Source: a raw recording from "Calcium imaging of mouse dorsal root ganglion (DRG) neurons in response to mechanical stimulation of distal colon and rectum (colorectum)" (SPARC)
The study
The authors image calcium in mouse dorsal root ganglia (DRG) kept ex vivo and still connected to the distal colon and rectum (colorectum), to characterise how colorectal sensory neurons respond to mechanical and chemical stimuli and where they lie. Only a small share of a ganglion's neurons serve the colon.

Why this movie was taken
It is one of many recordings across ganglia, mice and stimuli, and was not picked for its content. It shows the T13 DRG of a 29.7-week female, saline group. VGLUT2 sensory neurons express GCaMP6f (brighter when calcium rises); widefield. The file name suggests graded colorectal distension (15 to 60 mmHg steps), but this is not certain and onset times are not recorded. Top: fluorescence as deposited, reduced in size. Bottom: the same field aligned, showing each spot's rise over baseline relative to its surroundings (black none, white 4%), lightly smoothed in space and time. It hides field-wide changes; movement, focus shifts or drifting debris can light it up, and rings or crescents appearing with tissue shifts are probably dust. 175 frames cover about 35 s (timed from this mouse's other recordings); one frame in 12 was kept, so brief events can be missed. Scale unknown.

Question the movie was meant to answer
Do any neurons in this ganglion change their calcium signal during the recording, and if so where and when?

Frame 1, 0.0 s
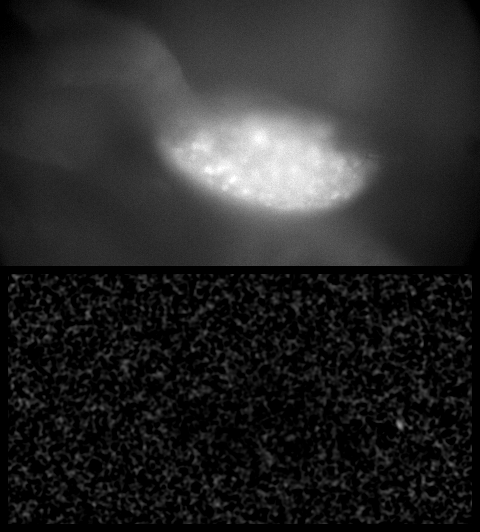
The T13 ganglion is a packed cluster of sensory cell bodies, each with an axon that splits into a branch to the periphery and a branch to the spinal cord. The pale stalk leaving one end is probably a root or the spinal nerve. VGLUT2-lineage neurons, which include most nociceptors and many mechanoreceptors, carry GCaMP6f, so the ganglion glows against the weakly fluorescent tissue around it. Individual somata stand out best along its lower margin, while deeper cells blur into a common haze.

If the colorectum is distended, stretch-sensitive endings in its wall should open mechanically gated channels and fire. From other work, spikes reaching the soma open voltage-gated calcium channels, and GCaMP brightens within a fraction of a second, then fades more slowly. Since few T13 neurons serve the colon, a response would probably be sparse, perhaps graded with pressure.

For now the ganglion appears quiet: no soma-sized rise stands out within it. Resting brightness mostly reflects indicator content and focus, not firing. The one compact rise lies just beyond the ganglion's tapered end, near a faint streak and outside the obvious somata, so debris or slight movement is likelier than a neuron already active.

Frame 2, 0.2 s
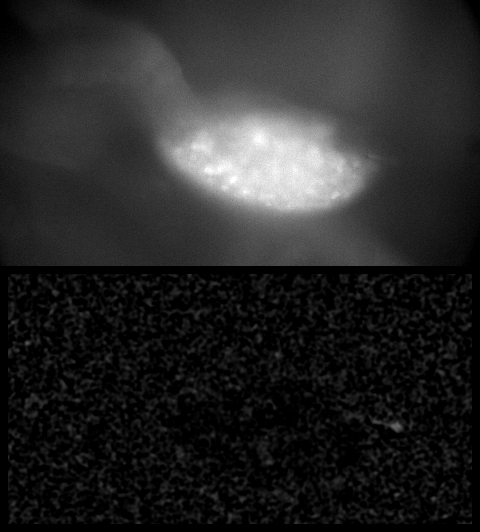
The ganglion's neurons still appear quiet 0.2 s on: no compact, soma-sized rise stands out above the flicker among the cell bodies, and the bright somata along the lower margin look as they did. If the colorectum is already being stretched, any T13 neurons that serve it are not yet showing a clear calcium rise at the soma.

The only change is at the tapered end, where the compact rise has stretched into a short streak pointing back toward the ganglion, while a thin strand there looks slightly different in the raw fluorescence. An active axon could in principle look linear, but a spike crosses this distance within milliseconds, so its calcium signal should brighten and fade along a fixed path. A signal that changes outline instead fits a loose fibre, a shred of connective tissue or debris swaying in the bath. This supports the earlier reading of movement, though two frames cannot settle it.

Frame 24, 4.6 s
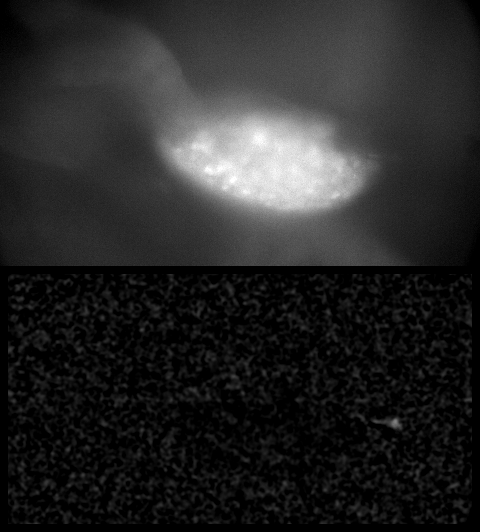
The T13 neurons show no clear calcium response over these 4.4 s: no soma-sized rise persists anywhere in the ganglion, and the bright cell bodies along its lower margin keep their relative brightness. Sustained firing should build up calcium and keep a soma bright across several frames, so if the colon is already distended, its neurons here are either not recruited or not firing enough to show. Brief or deep responses could still be missed.

The structure beyond the tapered end keeps its compact tip in nearly the same place while its tail toward the ganglion appears, fades and returns several times. That persistence makes freely drifting debris less likely and favours a tethered strand, perhaps loose connective tissue or a cut nerve fibre, rocking in the bath, possibly with superfusion flow. GCaMP6f could fade between bursts of spikes, but the tail also changes angle and outline, which calcium in a fixed axon would not do.

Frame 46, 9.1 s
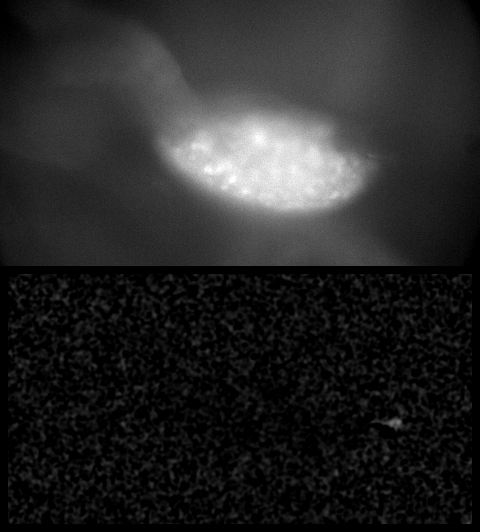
The T13 neurons still show no clear calcium response through 9.1 s: no soma-sized rise outlasts the flicker inside the ganglion, and the bright cell bodies along its lower margin keep their relative brightness. If distension has begun, it has not visibly recruited a neuron here. Colonic afferents with higher thresholds could still be silent at a low pressure, but the pressure at this moment is unknown.

The strand beyond the tapered end swings rather than signals. Its tip dips around 7.6 to 8.2 s as its tail tilts, then both return by 9.1 s to nearly the 4.6 s pose. The tip is therefore less fixed than I said earlier, and the strand is probably anchored on its ganglion side with the far end loose. A dark patch beside it at 6.0 and 9.1 s fits displacement, though subtracting the surroundings could also produce one. Calcium in a stationary axon would not make its path tilt and return.

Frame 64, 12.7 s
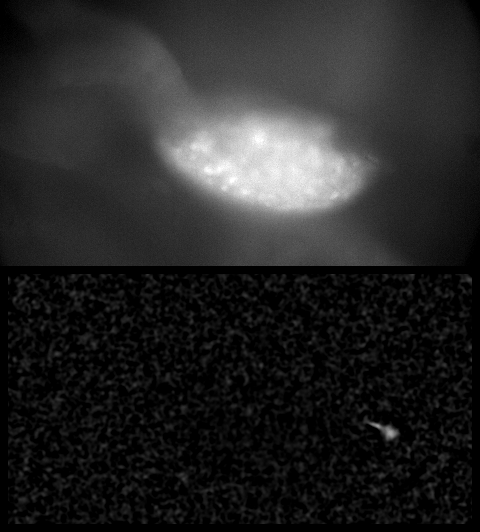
One T13 neuron probably fired briefly in this interval. A small, soma-sized rise appears beside the ganglion's brightest cell body at about 10.9 s, peaks near 11.3 s at about 2% over its surroundings, holds its place through 12.1 s and has nearly faded by 12.7 s. A rise within half a second and a slower fade, in one fixed spot, fit a short burst of spikes letting calcium into one soma. In colorectal ganglia GCaMP6f usually takes 1 to 2 s to return to baseline after spikes [PMC6513768], close to the fade here. The rise is only a few times the flicker and the tissue shifts slightly around 10 to 12 s, so a movement artefact next to a bright cell is not fully excluded. It was not sustained, and nothing links it to a pressure step. The other somata show no lasting rise.

The strand beyond the tapered end keeps rocking: it spreads at 10.3 s, nearly vanishes at 10.9 s, then alternates between tilted and level poses. It is stronger at 12.7 s, but its continual change of pose still argues for movement over calcium.

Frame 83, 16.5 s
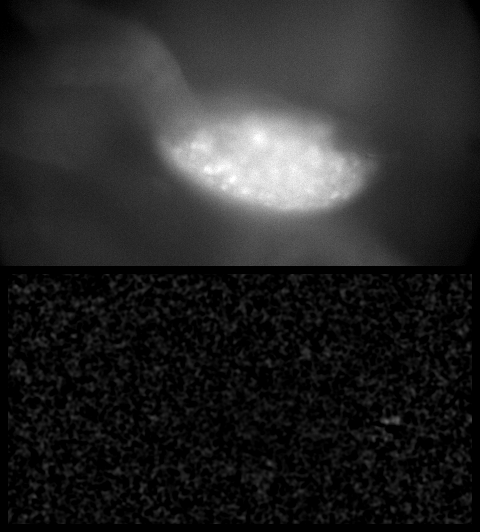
The T13 neurons again show no clear calcium response. The soma beside the brightest cell body, which may have fired near 12 s, does not light up again by 16.5 s. It therefore remains a single weak candidate, and repeated or sustained drive to that cell looks less likely. At 16.5 s a faint, compact rise appears among the lower-middle somata, but it barely exceeds the flicker and similar specks lie outside the ganglion, so it would have to hold its place in later frames to suggest calcium entry into a neuron.

The strand beyond the tapered end continues to swing: it levels at 13.9 s, blurs at 14.5 s, tilts again at 15.3 s, then levels and weakens by 16.5 s with a dark band just below it. Its weakening probably means that it has moved nearer its average position or shifted in focus, rather than that calcium has been cleared. The nearby somata do not brighten along with it, so nothing ties this motion to neuronal firing.

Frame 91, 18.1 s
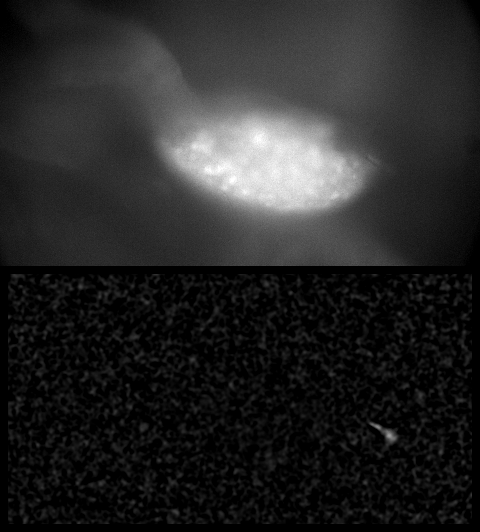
The T13 neurons still show no clear calcium response through 18.1 s. The faint rise among the lower-middle somata flickers at about the same place at 17.3 and 17.5 s, but it does not grow or last to 18.1 s. A weakly active cell is possible, but fixed-pattern noise or slight movement of a bright soma could look the same. The possible responder beside the brightest cell body stays silent.

The strand beyond the tapered end swings again: its tip dips from 16.7 to 17.1 s, it becomes a sharp tilted streak by 17.5 s, dims at 17.9 s and recovers by 18.1 s in nearly the same pose. That last dip alone could resemble calcium fading between bursts. But it follows a change of tilt, and at 18.1 s the strand shows as paired dark and bright lines in the raw fluorescence, so probably it is a loose fibre moving through focus.

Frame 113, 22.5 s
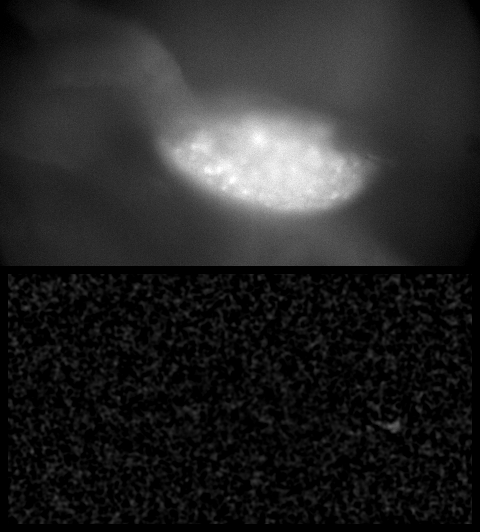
The T13 neurons stay without a clear calcium response through 22.5 s: no soma-sized rise holds its place in the ganglion. The faint rise among the lower-middle somata does not return, so it was probably flicker, and the possible responder beside the brightest cell body remains silent. If the colon is distended by now, any neurons serving it here are not being driven hard enough to build up visible calcium, or lie too deep to resolve.

The strand beyond the tapered end brightens with its tilt: it is strong and steep at 18.9 and 21.1 s, but faint and nearly level at 20.3 and 22.5 s. A loose fibre would do this, standing out most when it swings farthest from its baseline position. Calcium in a fixed axon has no reason to follow tilt. The swing may be driven by pulsing superfusion, although sampling is too sparse to establish a rhythm.

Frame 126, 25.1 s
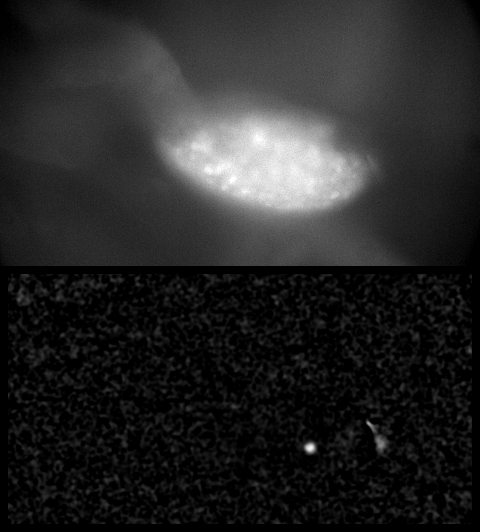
One T13 neuron has now very probably fired. A compact, round, soma-sized calcium rise appears inside the ganglion, between its centre and its tapered end and above the lower margin. In the raw fluorescence the soma is still at rest at 24.7 s, stands about 4% over its surroundings at 24.9 s and about 5% at 25.1 s, always in the same place; the faint glow at 24.7 s in the processed view comes from smoothing in time. A burst of spikes opening voltage-gated calcium channels would make GCaMP6f rise this abruptly, within about a fifth of a second. In similar preparations a single spike usually gives more than 3% [PMC6513768], so a few spikes could be enough, although out-of-focus glow from neighbouring cells probably dilutes the change here. Nearby somata stay quiet, so recruitment is sparse, as expected of a colonic afferent, but neither its target nor a pressure step is shown.

The strand fades by 23.7 s, returns nearly level and bright at 24.3 s, then swings steeply at 25.1 s, so its brightness follows tilt less closely than I said. A jolt could accompany that swing, but general movement should not light just one round soma.

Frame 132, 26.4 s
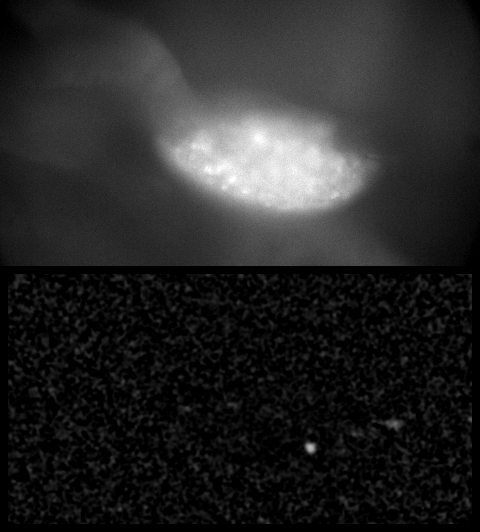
The neuron that lit up at 25.1 s is now clearing its calcium. Its soma stays near or above the top of the scale until about 25.7 s, then dims from 25.9 s but is still well above its surroundings at 26.4 s. This fast rise and slower decline, in one fixed round soma, is what a short burst of spikes would give: channels close once firing stops, pumps and mitochondria remove calcium, and GCaMP6f releases it with a lag. That strengthens the case for real firing. Continued spiking at a falling rate could look similar, and one frame in 12 cannot separate the two. No neighbouring soma joins in, so recruitment still stops at this one cell.

The strand swings from steep to nearly level while the soma holds its place and shape, and fades by 26.1 s. The neuron's signal therefore does not follow that movement, which makes a motion artefact less likely.

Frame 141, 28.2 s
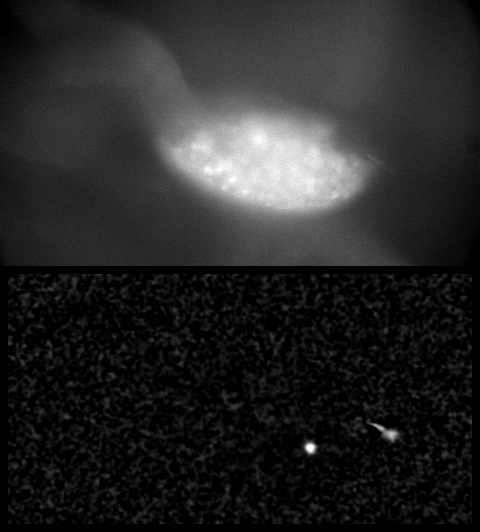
The neuron fires again before it has finished clearing its calcium from the first burst. Its soma falls to about 3.7% over its surroundings at 26.6 s, a little over half of its first peak, turns upward by 27.0 s and reaches about 6.5% by 27.8 s in the same round spot. Renewed spiking would let calcium in faster than pumps and mitochondria remove it, so the second rise builds on what remains of the first. It climbs back to about the same height as the first peak, near 6.4%, so the second drive was at least enough to restore the earlier calcium level. This is not a single short burst: the cell is being driven repeatedly, or continuously at a varying rate. Ongoing stretch of its receptive field could do this, as could spontaneous firing, and no stimulus timing separates them.

No other soma joins in. The strand fades at 27.6 and 27.8 s while the soma stays bright, again separating the neuron's signal from that movement.

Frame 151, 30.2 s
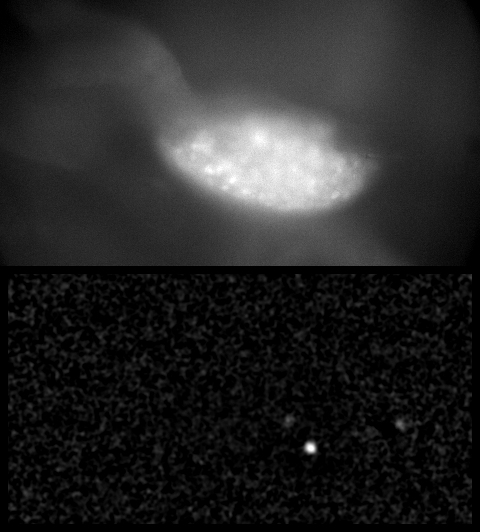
The active neuron keeps firing, and a second T13 neuron is probably starting to join it. In the raw fluorescence the first soma holds a flat level, about 6% over its surroundings, until about 29.8 s. After its first rise it lost nearly half its signal in just over a second, so a level that does not fall for some 2 s needs continued calcium entry, most simply from ongoing spikes. Sustained drive would suit a slowly adapting stretch afferent, but spontaneous firing remains possible.

A faint, round, soma-sized rise, farther from the lower margin and closer to the ganglion's centre, builds from about 29.8 s and reaches roughly 1.5% at 30.2 s. It is broader and weaker than the first cell, as a neuron lying out of focus would look, so its true calcium change may be larger. This could be a neuron with a higher threshold or weaker drive beginning to fire.

The strand dims, steepens at 29.6 s and shrinks to a compact patch by 30.2 s, while the first soma barely changes.

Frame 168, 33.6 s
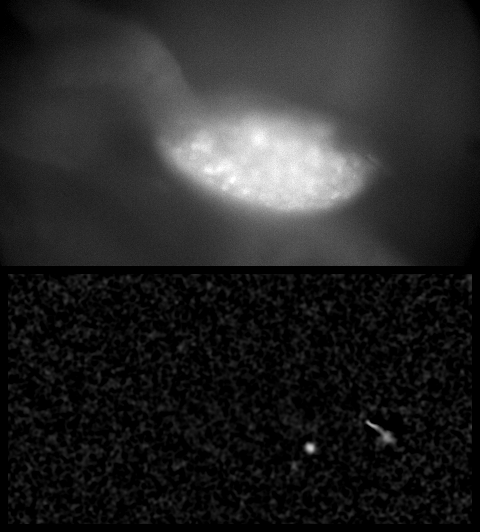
The first neuron eases to a lower but sustained calcium level, and the second one is active only briefly. The first soma starts to fall at about 30 s, drops from about 6% to about 4.3% over its surroundings by 32 s, then stays nearly level to 33.6 s. This fall, just under 1% per second, is less than half as fast as after the first burst, and it stops well above rest. GCaMP6f in colorectal ganglion somata usually returns to baseline within 1 to 2 s of spiking [PMC6513768], so firing has probably slowed without stopping, as in a slowly adapting afferent or as a stimulus eases. A larger calcium load could also contribute: in DRG neurons, mitochondria help set recovery after large loads [PMC6709205].

The second soma's rise holds its place from about 30.0 to 32.0 s, then sinks into the flicker. That persistence favours a weak burst over noise, in a deeper, blurred cell. A fainter spot near the lower margin at 33.6 s has only just appeared.

The strand keeps swinging, and almost disappears at 33.0 s without affecting the first soma.

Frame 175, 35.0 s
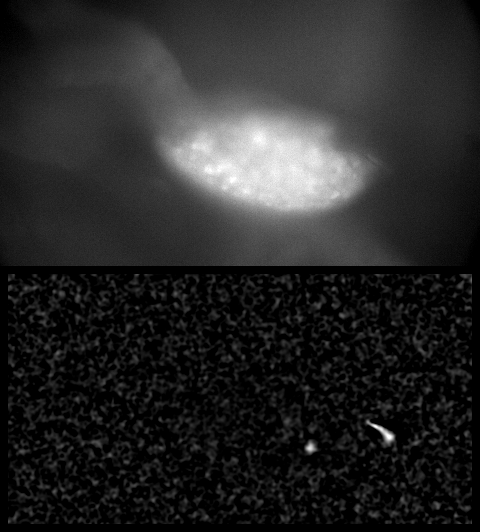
The first neuron still holds raised calcium as the recording ends. Its soma stays near 4% over its surroundings, about two thirds of its plateau, and sags only slightly by 34.8 s, so it has not returned to rest some 10 s after it first lit up. A level that barely falls points to continuing low-rate firing more than to simple clearance, though slow release of stored calcium could add to it. The slight brightening at 35.0 s comes with stronger flicker across the whole field, so it is not evidence of new spikes.

The faint spot near the lower margin is probably another brief burst in a dim or deep neuron. In the raw fluorescence it jumps to about 2% over its surroundings between 33.4 and 33.6 s and fades over about a second, the fast rise and slower decay expected of a few spikes, and clearly above the noise. The second neuron shows no clear return.

The strand dims until 34.2 s and then brightens while the soma fades, again separating the two.

In this recording, then, one T13 neuron clearly responds from about 24.8 s, a second probably fires near 30 to 32 s, and brief weak rises near 11 and 34 s are probably two more cells. That sparseness would suit colonic afferents, but without stimulus timing it could also be spontaneous activity.

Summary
T13 sensory neurons carry signals from peripheral endings to the spinal cord. From other work, spikes invading the soma open voltage-gated calcium channels, and GCaMP6f reports the calcium that enters, usually returning to baseline within 1 to 2 s of spiking [PMC6513768]. For about 24 s the VGLUT2-lineage neurons stay largely silent; the exception is a brief rise of about 2% beside the brightest soma, from 10.9 to about 13 s, probably a short burst. One neuron, between the ganglion's centre and its tapered end, then lights up abruptly between 24.7 and 24.9 s. It peaks near 6.4% over its surroundings at 25.3 s, dips to about 3.7% at 26.6 s, returns to about 6.5% by 27.8 s, holds level until about 29.8 s, falls to about 4.3% by 32 s and stays near 4% to the end. Repeated, then slowing, spiking would explain this course. A second, weaker rise nearer the centre lasts from about 30 to 32 s, and a brief one near the lower margin follows at 33.6 s. The streak beyond the tapered end changes tilt throughout and is probably a loose fibre swaying in the bath, not an active axon.

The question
Yes: at least one neuron changes its calcium signal, and the movie answers this clearly for that cell. It shows no rise at 22.5 s, is bright and round at 28.2 s, and remains raised in the same place at 35.0 s. Its fixed position, while the nearby streak moves and fades independently, argues against a motion artefact. A second responder, at 30 to 32 s, is probable: in another recording of this ganglion the same spot rises more strongly, for several seconds. The rises near 11 and 34 s exceed the noise but are small and occur once each. Deep, very brief or field-wide responses could be missed. The movie does not show whether distension caused any response or whether these neurons serve the colorectum.

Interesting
1. The main responder starts abruptly and holds its high level, with one dip, for about 5 s. That matches the 5 s pressure steps used in related work [PMC6513768], and in an L6 distension recording of this dataset many neurons switch on together for about 5 s. T13 lies on the splanchnic pathway, where low-threshold muscular afferents are rare and many afferents need strong stretch [PMC6288476], so a cell silent until a late, high step is a reasonable guess. Against it, the cell stays raised afterwards, and neither of two other recordings of this ganglion shows it responding, perhaps because it was out of focus. Synchronised pressure and repeated distensions in one focal plane would test this.

2. After about 30 s its calcium settles at two thirds of the plateau instead of clearing, although it lost nearly half its signal within about a second after the first peak. I am fairly confident of the difference. Continued low-rate firing is the simplest cause; slow mitochondrial release after a large load could add to it, since mitochondria contribute to recovery from large loads in DRG neurons [PMC6709205]. Soma recording with a blocker of mitochondrial calcium uptake could separate these.

3. The responder is not one of the somata that look bright at rest, and its rise is hard to see in the raw fluorescence. It may hold little indicator or calcium at rest, or lie beneath other cells' glow. This is a tentative reading; confocal or two-photon imaging, with retrograde tracing from the colorectum, could establish its depth, resting signal and target.

